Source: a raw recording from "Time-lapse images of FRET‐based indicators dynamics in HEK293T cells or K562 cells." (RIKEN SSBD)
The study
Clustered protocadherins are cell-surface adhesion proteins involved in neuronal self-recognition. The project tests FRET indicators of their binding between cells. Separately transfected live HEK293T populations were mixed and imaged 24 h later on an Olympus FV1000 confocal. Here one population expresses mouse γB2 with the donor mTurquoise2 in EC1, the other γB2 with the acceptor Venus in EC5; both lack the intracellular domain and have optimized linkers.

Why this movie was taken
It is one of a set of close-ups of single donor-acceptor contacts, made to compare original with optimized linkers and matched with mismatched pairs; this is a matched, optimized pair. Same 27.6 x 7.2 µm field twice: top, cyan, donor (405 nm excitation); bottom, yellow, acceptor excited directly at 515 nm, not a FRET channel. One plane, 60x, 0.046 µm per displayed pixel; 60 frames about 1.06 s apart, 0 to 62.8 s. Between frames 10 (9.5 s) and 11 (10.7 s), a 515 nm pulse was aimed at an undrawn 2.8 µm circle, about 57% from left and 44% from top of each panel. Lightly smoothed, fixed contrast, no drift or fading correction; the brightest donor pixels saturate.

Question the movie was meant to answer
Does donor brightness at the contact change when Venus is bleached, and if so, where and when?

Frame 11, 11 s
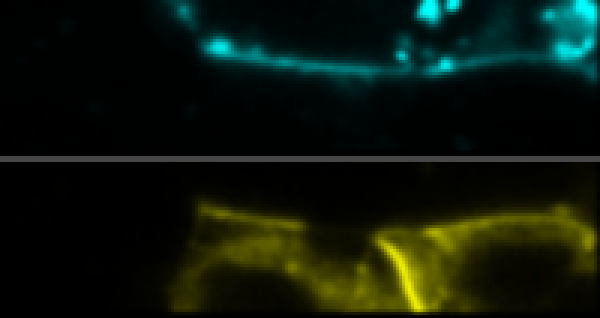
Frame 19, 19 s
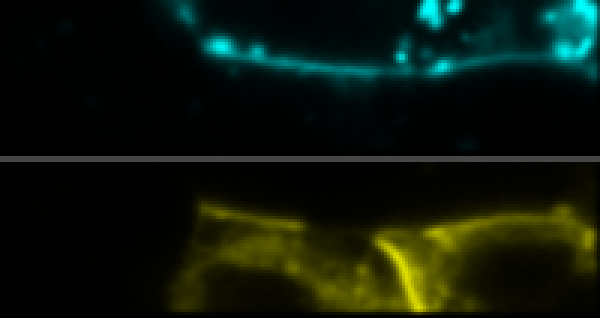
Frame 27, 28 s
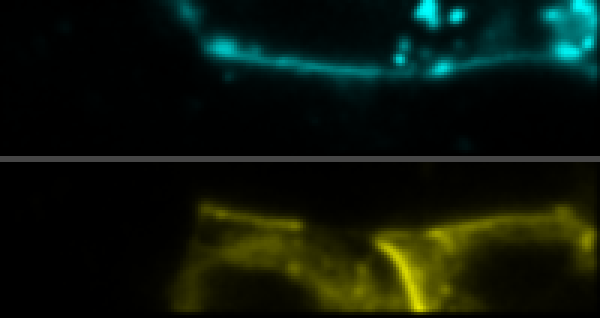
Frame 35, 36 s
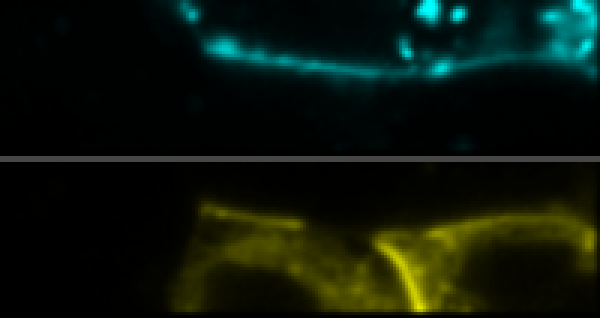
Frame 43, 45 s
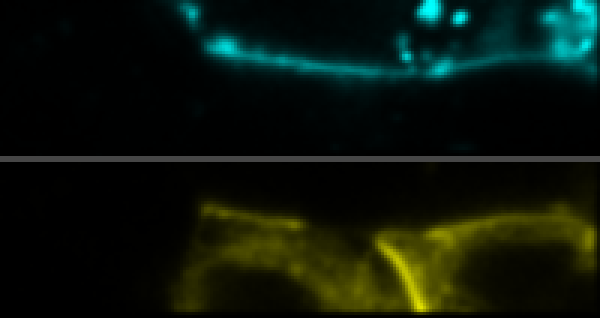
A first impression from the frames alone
Venus-γB2 in one continuous membrane hardly enters the bleached gap in 52 s, although it lacks the intracellular domain. Frames: the end of the gap stays at the same place and about as sharp from 11 s to 63 s, while the cytoplasm beneath partly refills. Knowledge: a freely diffusing single-pass protein would usually blur this edge by a micrometre or more in that time. Inference: extracellular contacts, in trans, in cis or as a lattice, hold γB2 in place. Gaps also last at mismatched contacts in the same set, so trans binding to the donor cell may not be the cause. The new question is what slows a protein with no cytoplasmic anchor.

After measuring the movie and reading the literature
Tailless protocadherin hardly moves at cell contacts
In five of five movies that could be measured, the edges of a bleached spot on a cell-contact membrane stayed nearly as sharp for about 50 seconds, although the protocadherin there lacks its internal tail; what holds it in place was not tested.

No test of cause was possible in this set: it has no inert single-pass control, no bleached free membrane and no binding mutants. What follows is firm on movement and weak on mechanism.

A cell-surface protein that floats freely should blur the edge of a bleached spot within seconds. Venus-gB2, which crosses the membrane once and lacks its intracellular part, barely does so. In the main movie the left edge is 0.37 um wide after the pulse and 0.45 um at the end, an apparent diffusion coefficient of 0.0003 um2/s, at most 0.0007. With the membrane line separated from cytoplasmic glow the edge does not widen and no line returns. The method detects injected movement, reading small values somewhat low, and the cytoplasm beneath recovers up to 37%.

Across 5 of 5 fitted movies, 8 of 8 edges stay below 0.0017 um2/s, 3 movies matched and 2 mismatched. A sixth movie was too irregular to fit. Two edges show slight spreading beyond their intervals and two show impossible narrowing, so the limit is about 0.002 um2/s and complete immobility is not shown. Smoothing, one focal plane and fading can shift these values slightly, but they cannot keep a freely diffusing edge sharp; the unfitted edges lie against bright junctions.

The donor channel agrees in part. In 3 of 3 matched movies the donor jumps 1.20 to 1.36-fold in the bleached stretch and is 1.18 to 1.36-fold at the end; relative to the flanks about a quarter of that gain is lost, by partial exchange or by Venus fading. In 2 of 2 mismatched movies raw donor does not jump, yet the edges stay. Binding to the facing donor cell is therefore not the only restraint. Averaged recovery, corrected for fading and background, is highest in those two movies (0.10 and 0.26, against -0.13 to 0.08), which may mean weaker hold, but the estimate is fragile.

Ectodomain assembly is favoured, at about 50%. The nearest paper opened, PMC11830823, shows ordered arrays of gB4 without its intracellular domain between HEK293 cells. Tailless E-cadherin loses its specific immobility (PMC4728362), and LI-cadherin in HEK293 contacts moves at 0.124 um2/s (PMC3478510). These are other proteins and conditions. Assembly with other acceptor cells, general crowding and cross-linking by the full-power pulse remain open.

The source paper (PMC8593154) plots Venus over time, by its Fig. 2d caption, but does not discuss movement; I could not see the figure. What is left as new is a live limit on movement for tailless gB2. The deciding test is the same bleach on free membrane, with interface mutants and an inert tailless protein, at lower pulse power.

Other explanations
(1) Acceptor-only assembly, cis or trans with neighbouring acceptor cells, independent of the donor cell: about 20%. For: mismatched edges also stay (2 of 2); acceptor-acceptor junctions adjoin several gaps. Against: no second acceptor membrane is resolved along the fitted lines. (2) Generic crowding, cortical corrals or contact geometry slowing any protein: about 18%. For: mismatched result, no inert control. Against, from other cells and constructs: inert membrane GFP and a non-binding cadherin have only 26-31% immobile fractions at junctions (PMC4728362); LI-cadherin in HEK293 contacts has D = 0.124 um2/s (PMC3478510). (3) Cross-linking or damage by the full-power pulse: about 10%. For: about 90% bleaching in one frame. Against: only that a cross-linking control in PMC4728362 was negative, at milder bleaching; not tested here. (4) Measurement artefact (fading, smoothing, cytoplasm glow, registration): about 2%. For: errors of about +/-0.001 um2/s between edges. Against: injection test and, in the main movie, two profile methods agree.

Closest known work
Nearest: PMC11830823 (opened, by passages): gB4 lacking its intracellular domain forms ordered zigzag arrays at HEK293 contacts; same truncation, another isoform, fixed structure, no FRAP hit. Left as new here: a live bound on movement of tailless gB2 at contacts, and that it also holds at 2 mismatched contacts. PMC8593154 (opened): source, same constructs and bleach traces, mobility not discussed. PMC8901172 (opened, by passages): cis/trans zipper model, cites liposome tomography (Brasch 2019, not opened); no FRAP hit. PMC4728362 (opened, by passages): tailless E-cadherin loses its specific immobility; opposite behaviour. PMC3478510 (opened, by passages): LI-cadherin in HEK293 contacts, D 0.124 um2/s, about 60-fold or more above the limit here; it also quotes 90% immobile or 0.0007 um2/s for E-cadherin in mature plaques, so such slow values are known for an adhesion protein with its tail. PMC3847041 (opened, no FRAP match).

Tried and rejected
Gap-average recovery, all values. Normalised, fading-corrected, local background removed: main -0.13, other2 0.02, other3 0.08, other5 (mismatched) 0.10, other6 (mismatched) 0.26; without background removal 0.11, 0.03, 0.03, 0.13, 0.18. The two mismatched movies are highest with background removed, which could mean that trans binding adds to the hold. It is not claimed: n = 2 against 3, the correction divides by a reference that fades to 0.34-0.38, other6 drifts 1.7 px in y and has a punctum in its gap, and raw gap signal rises only 0.135 -> 0.154 (other6) and is flat in other5 (0.119 -> 0.118). Main is unreliable by this method because cytoplasm refills below the line. Ridge separation was run only on main, not on the other movies. Right edges of other5 and other6 were not fitted because they abut bright junctions; other6 left was fitted, but its floor rises 0.02 -> 0.15, which makes its negative D untrustworthy.

